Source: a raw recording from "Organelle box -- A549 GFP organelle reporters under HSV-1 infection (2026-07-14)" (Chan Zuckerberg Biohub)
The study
Live A549 human lung adenocarcinoma cells, each well carrying one GFP-tagged organelle marker, are left uninfected or given mCherry-tagged herpes simplex virus 1 (HSV-1) at MOI 3 and filmed on a spinning-disk confocal every 3 hours.

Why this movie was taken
It is one of 32 infected fields (wells C6, D6) filmed with this marker, alongside 17 uninfected fields (A6, B6); it was not chosen for what it shows and may be uneventful. This field is in well D6. Top left: GFP-tagged ATP1B3, a plasma membrane marker, as a maximum projection that may not span the cells' whole depth. Top right: label-free phase, one plane. Bottom left: the virus's mCherry, which fills infected cells, one plane. Bottom right: Hoechst (DNA), one plane. Six frames, at 0, 3, 6, 9, 12 and 15 h after virus was added; 0.351 µm per pixel. Cells can move, divide or detach unseen between frames. Fluorescence is shown at fixed contrast with gamma 0.7, and the brightest parts can saturate. Bleaching, drift and focus are not corrected.

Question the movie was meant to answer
Do the ATP1B3 signal, cell shape, nuclei and viral mCherry signal change over 15 h after virus is added, and if so when and in which cells?

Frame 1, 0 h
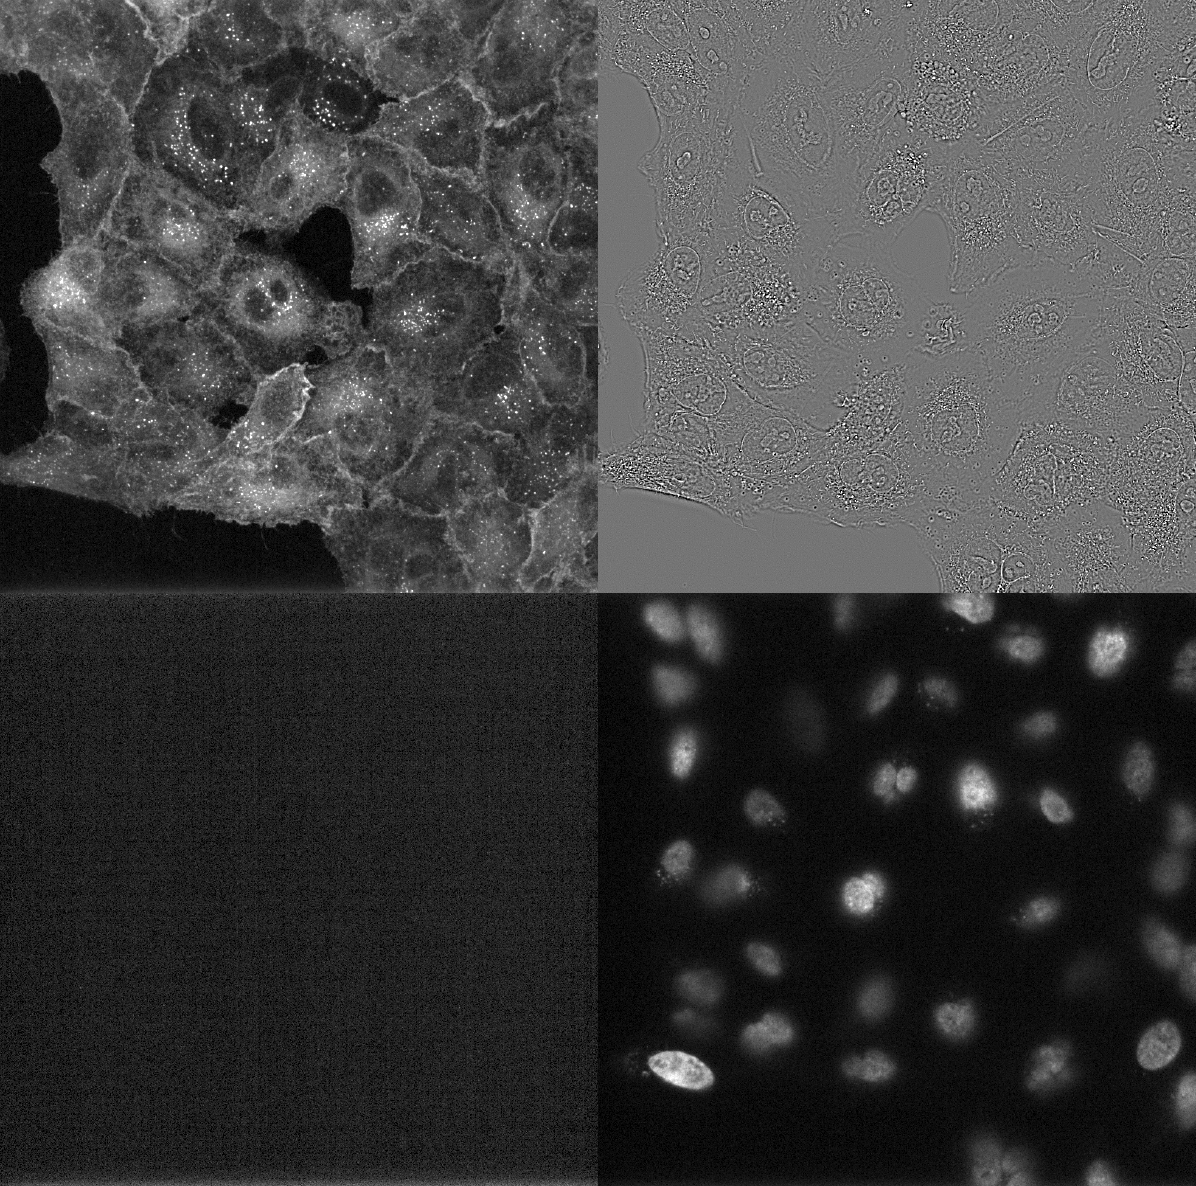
These A549 cells form a flat epithelial sheet, and ATP1B3, the β3 subunit of the Na⁺/K⁺-ATPase, reports their surface. β subunits are known to help the catalytic α subunit fold, leave the ER and reach the plasma membrane, where the pump maintains the ion gradients behind cell volume and membrane potential. Here ATP1B3 traces cell-cell borders and ruffled free edges, and also marks bright, often perinuclear puncta, probably endosomes, lysosomes or Golgi-derived carriers cycling the protein.

HSV-1 is about to test this organisation. In other work, its capsids deliver DNA to the nucleus, where replication compartments displace host chromatin, while later steps remodel membranes and loosen adhesion. At MOI 3, Poisson statistics predict about 95% of cells receive an infectious particle, though nominal titres may not hold in A549.

At the start the cells look uninfected: the mCherry panel shows only camera noise, as expected before viral genes are expressed, so entry itself would be invisible. Most cells are spread and joined, with a few gaps and an open margin. Nuclei are mostly oval with visible nucleoli, though some are lobed or paired and Hoechst brightness varies, partly with focus. Granular cytoplasm, ATP1B3 puncta and irregular nuclei therefore predate any viral effect.

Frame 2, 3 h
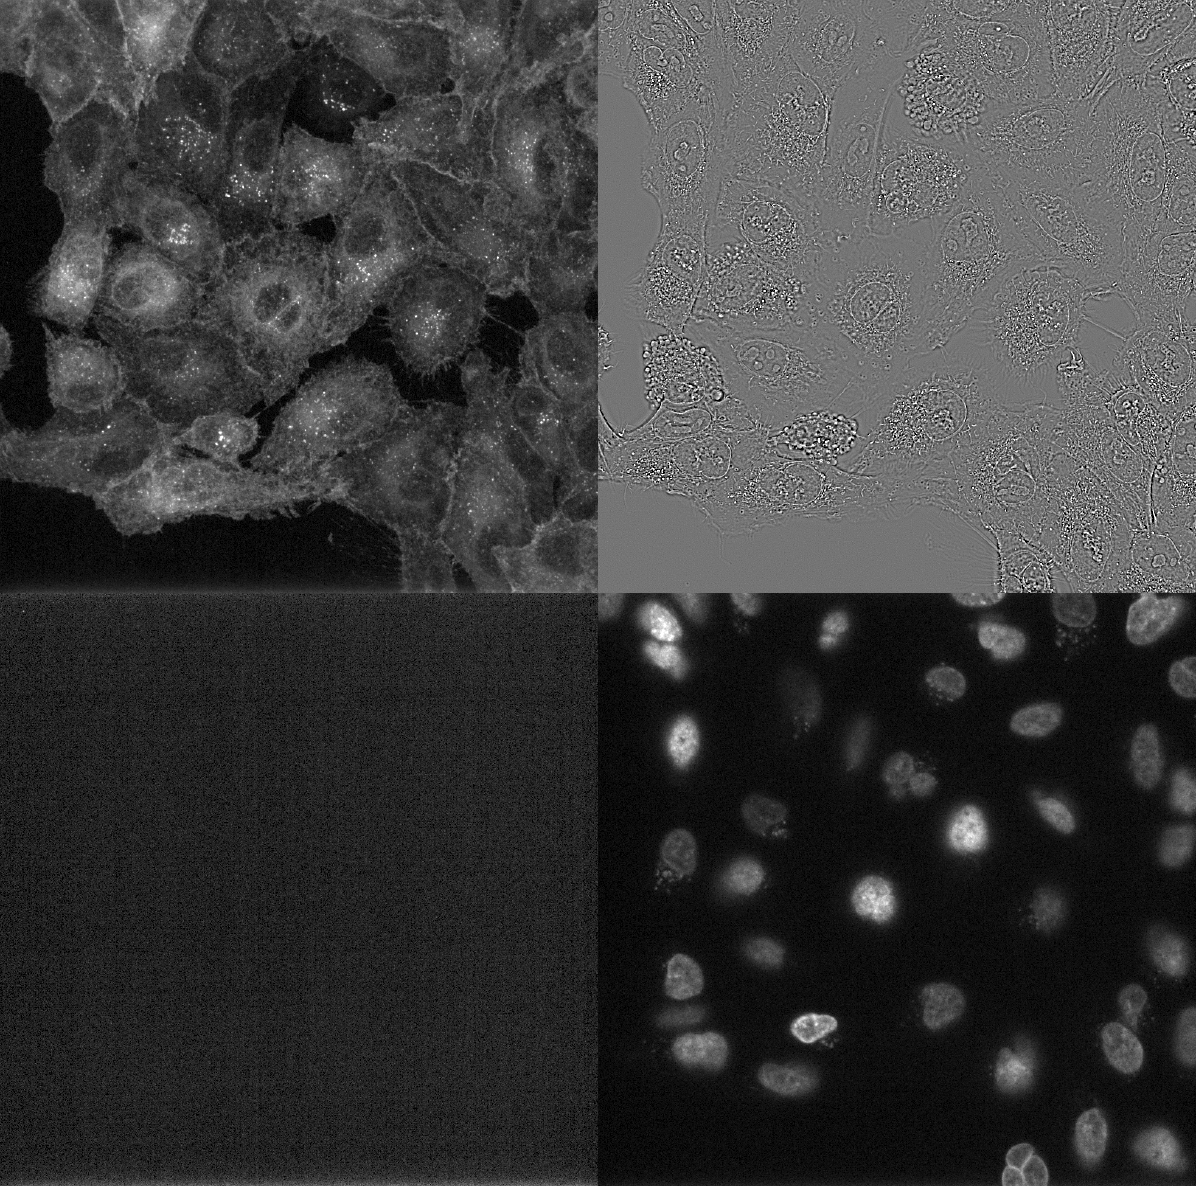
The sheet is remodelling before the virus reports itself. The mCherry panel still shows only noise, so no cell has yet accumulated detectable reporter, although entry and immediate-early transcription could already be under way. ATP1B3 shows neighbours separating: the central gap has largely filled as cells spread into it, while new gaps open among cells to either side. One cell beside a new gap has a spiky border, probably retraction fibres left where adhesions still hold as its edge pulls in. Total cover barely changes, so cells are being redistributed more than lost. Diffuse ATP1B3 is slightly dimmer, but no more than in some uninfected fields.

Three cells are now covered in rounded blebs: one near the top, one at the left margin and one near the lower margin. Blebs usually form where actomyosin contraction drives cytoplasm past a weakened cortex. Uninfected fields contain blebbing cells too, so this need not be viral. The lower blebbing cell also has a small, bright nucleus with Hoechst concentrated at its rim, suggesting condensed chromatin from stress or early infection. Elsewhere, sharper nuclear outlines may reflect focus. Early HSV-1 signalling could loosen adhesion, but ordinary A549 migration or handling could produce the changes seen so far.

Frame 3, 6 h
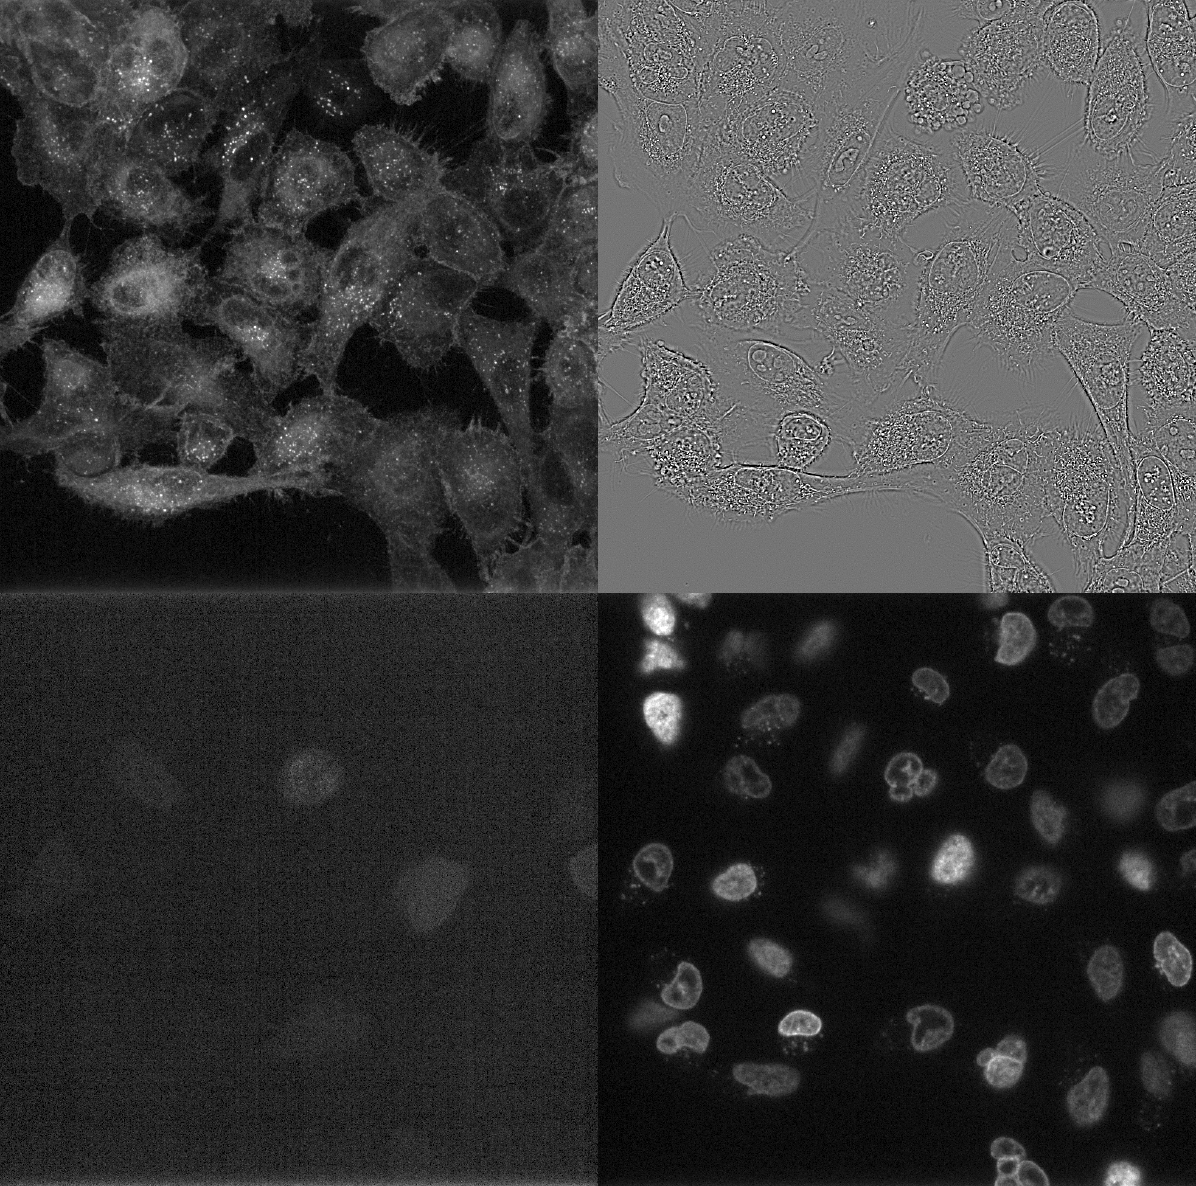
Viral gene expression has now crossed the detection limit in some cells: faint mCherry fills about seven scattered cell bodies, each at a different level. Entry or early transcription probably ran at a different pace in each, so dark cells may simply lag.

The clearest of these cells also have remodelled nuclei. Hoechst has withdrawn to the rim and irregular clumps, leaving dark interiors, as in the large cell above the lower margin. That fits replication compartments pushing host chromatin aside, although enlarged nucleoli or focus could contribute. A cell near the left margin shows the same hollowing with barely detectable mCherry. A lower-left cell, heavily blebbed at 3 h, has a rimmed nucleus and no detectable reporter, a hint that nuclear change can come first. Evenly stained nuclei persist nearby, and the trilobed nucleus already had its lobes at 3 h.

ATP1B3 outlines wider gaps, tapered cells and spiky retracting edges, while its puncta persist. Uninfected fields narrow their gaps over the same interval, which points to infection, yet dark cells retract too, so contraction does not track mCherry cell by cell. The lower cell with the small bright nucleus has lost its blebs and rounded up, still mCherry-dark, while the upper cell keeps blebbing.

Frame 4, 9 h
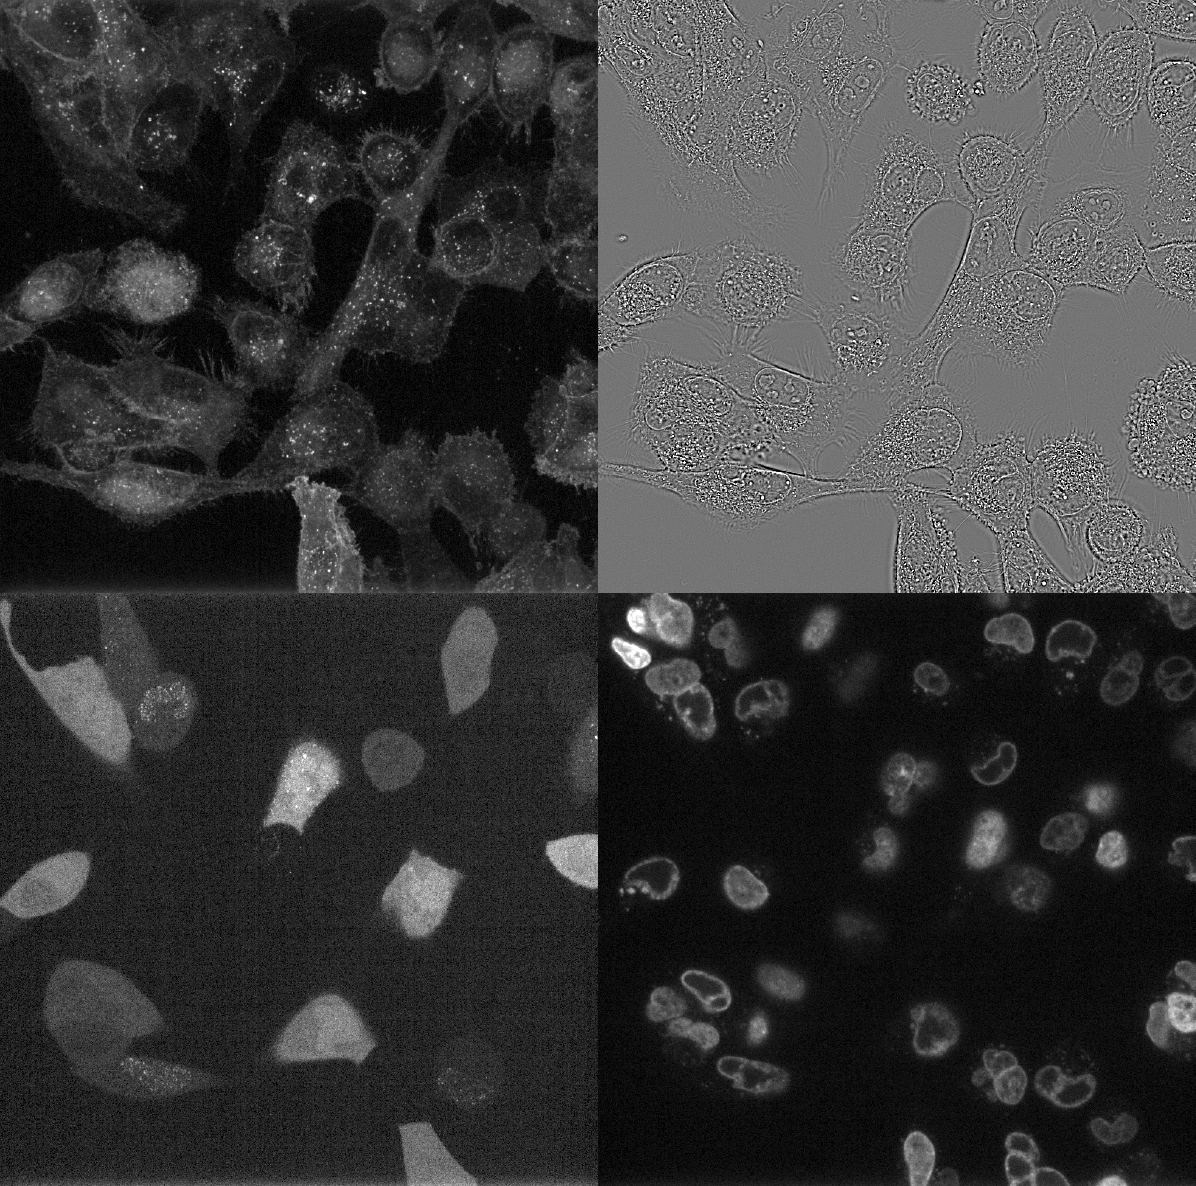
Viral gene expression has accelerated: cells that were barely detectable at 6 h now glow strongly, and more than a dozen carry mCherry. Levels still differ, and several cells show reporter specks of unclear origin.

Host chromatin is reorganising in the same cells. The left-margin cell, hollowing and only faintly positive at 6 h, is now strongly mCherry-positive, with Hoechst reduced to a thin rim and clumps, so its nuclear change and reporter advanced together. In the lower-left group, where a rimmed nucleus was mCherry-dark at 6 h, a strongly hollow nucleus now lies in a positive cell, probably the same one. Reporter level does not predict hollowing, however: some dim cells have strongly marginated chromatin, while some bright ones remain mottled, partly perhaps through focus.

ATP1B3 shows the sheet breaking into strands and compact, spiky cells, whereas uninfected sheets keep closing. Diffuse ATP1B3 over cell bodies has fallen to about half its starting level, more than in uninfected fields, so bleaching alone is an unlikely cause. Dark cells have dimmed about as much as positive ones and compact as well, so neither loss follows reporter cell by cell. A right-margin cell is blebbing. The small cell near the lower margin is no longer recognisable; debris and a smaller DNA body nearby suggest it died, though it could have moved.

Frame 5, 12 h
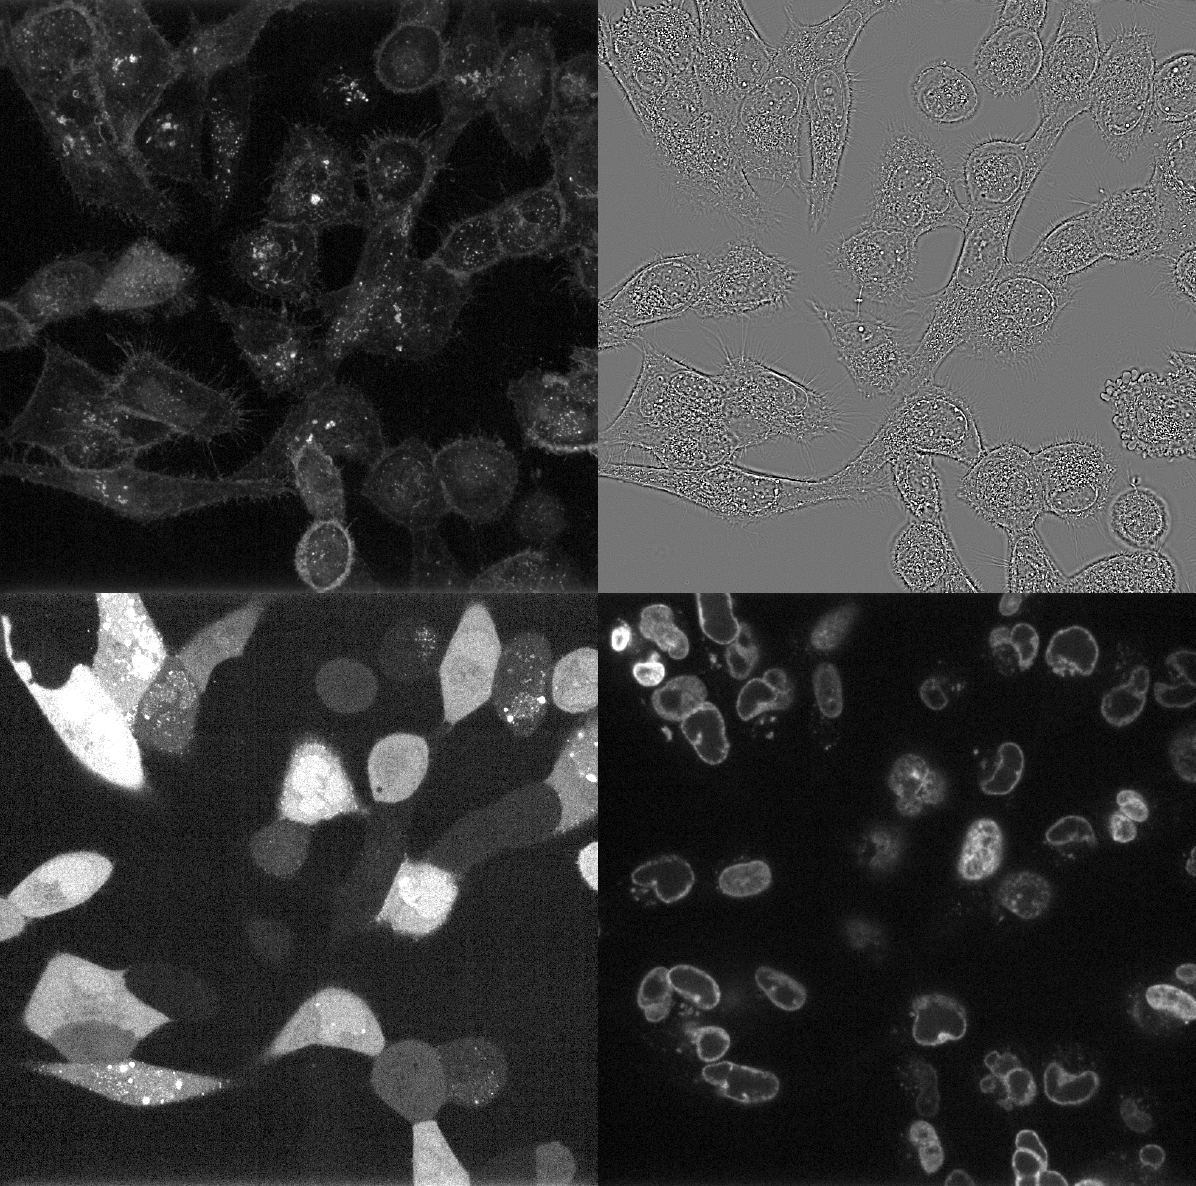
Most of the lagging cells are now catching up: about thirty carry mCherry, and several that led at 9 h are near saturation. Cells only now faintly positive probably started late; in Vero cells, first expression can differ by more than 3 h within one infected culture [PMC5671993]. A second round of infection would leave little time to make reporter.

Two latecomers, the strand cell at the centre and one in the lower-left group, were dark with fairly even Hoechst at 9 h. Now their reporter is barely visible and their chromatin is already patchy or marginated. Chromatin displacement therefore accompanies the first detectable mCherry; 3 h gaps cannot show which leads.

In a few cells, reporter specks have become larger, brighter bodies, possibly mCherry collecting in lysosomes or autophagosomes.

Diffuse ATP1B3 has dimmed further, to about 40% of its starting level, while juxtanuclear clusters stand out. Reduced synthesis through host shutoff or altered trafficking could explain this. One mCherry-dark cell with an evenly stained nucleus stays comparatively bright, but it too has dimmed since 9 h.

Retraction is not uniform: some cells round, while others lengthen. The upper cell that blebbed through 9 h is now smooth, round and mCherry-positive, so its blebbing was not terminal. The right-margin cell still blebs and is mCherry-dark.

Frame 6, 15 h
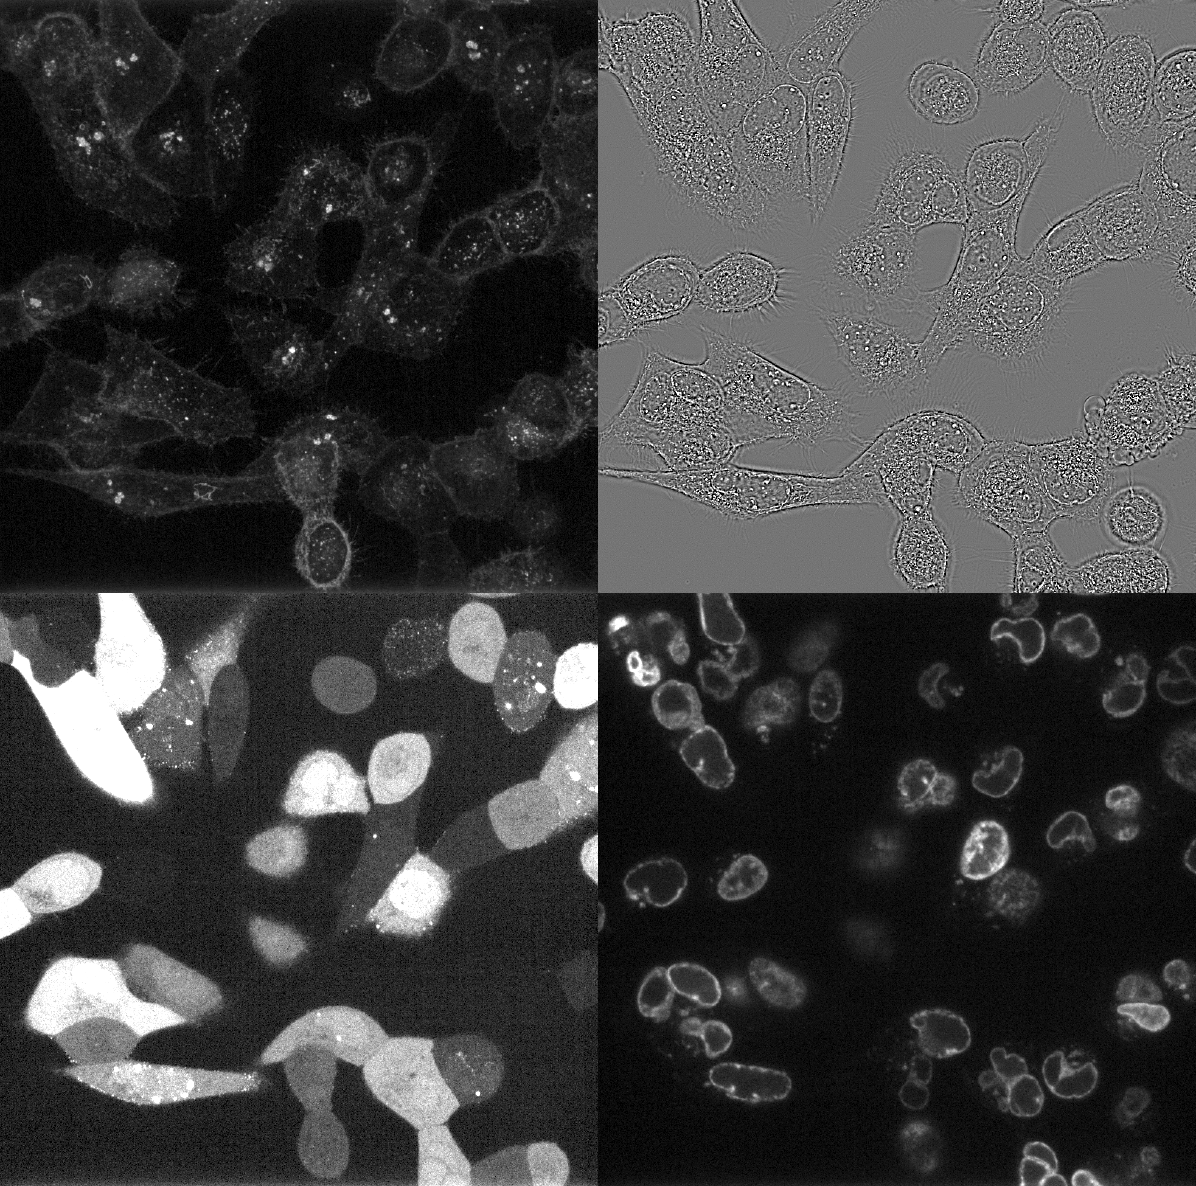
Viral gene expression now reaches nearly the whole field, mostly as late starters catch up. More than thirty-five cells carry mCherry: the two cells left of centre and the lower-left latecomer have brightened sharply, while the slender upper cell and the lower pair, dark or barely detectable at 12 h, now express it. With this timing, delayed first-round expression remains likely, though early spread from neighbours cannot be excluded.

The left cell that kept bright ATP1B3 is informative. Its even chromatin has become patchy and its diffuse ATP1B3 has dropped again, yet reporter is only just detectable. ATP1B3 was already falling here between 9 and 12 h, while the cell was dark, so that loss can begin before visible mCherry, although compaction and focus complicate the reading.

Elsewhere, marginated chromatin and juxtanuclear ATP1B3 clusters persist, perhaps retained or internalised protein, while diffuse ATP1B3 is down to about 30% of its starting level. Cells remain attached with spiky edges, without wholesale lysis. At the upper-left margin, however, small, very bright nuclei have become rings and fragments, suggesting that a few cells are dying. The right-margin cell has compacted and still blebs on its free sides, with one bleb much larger than before. It remains mCherry-dark, although its outer neighbour is now faintly positive, so the fate of its blebbing is unresolved.

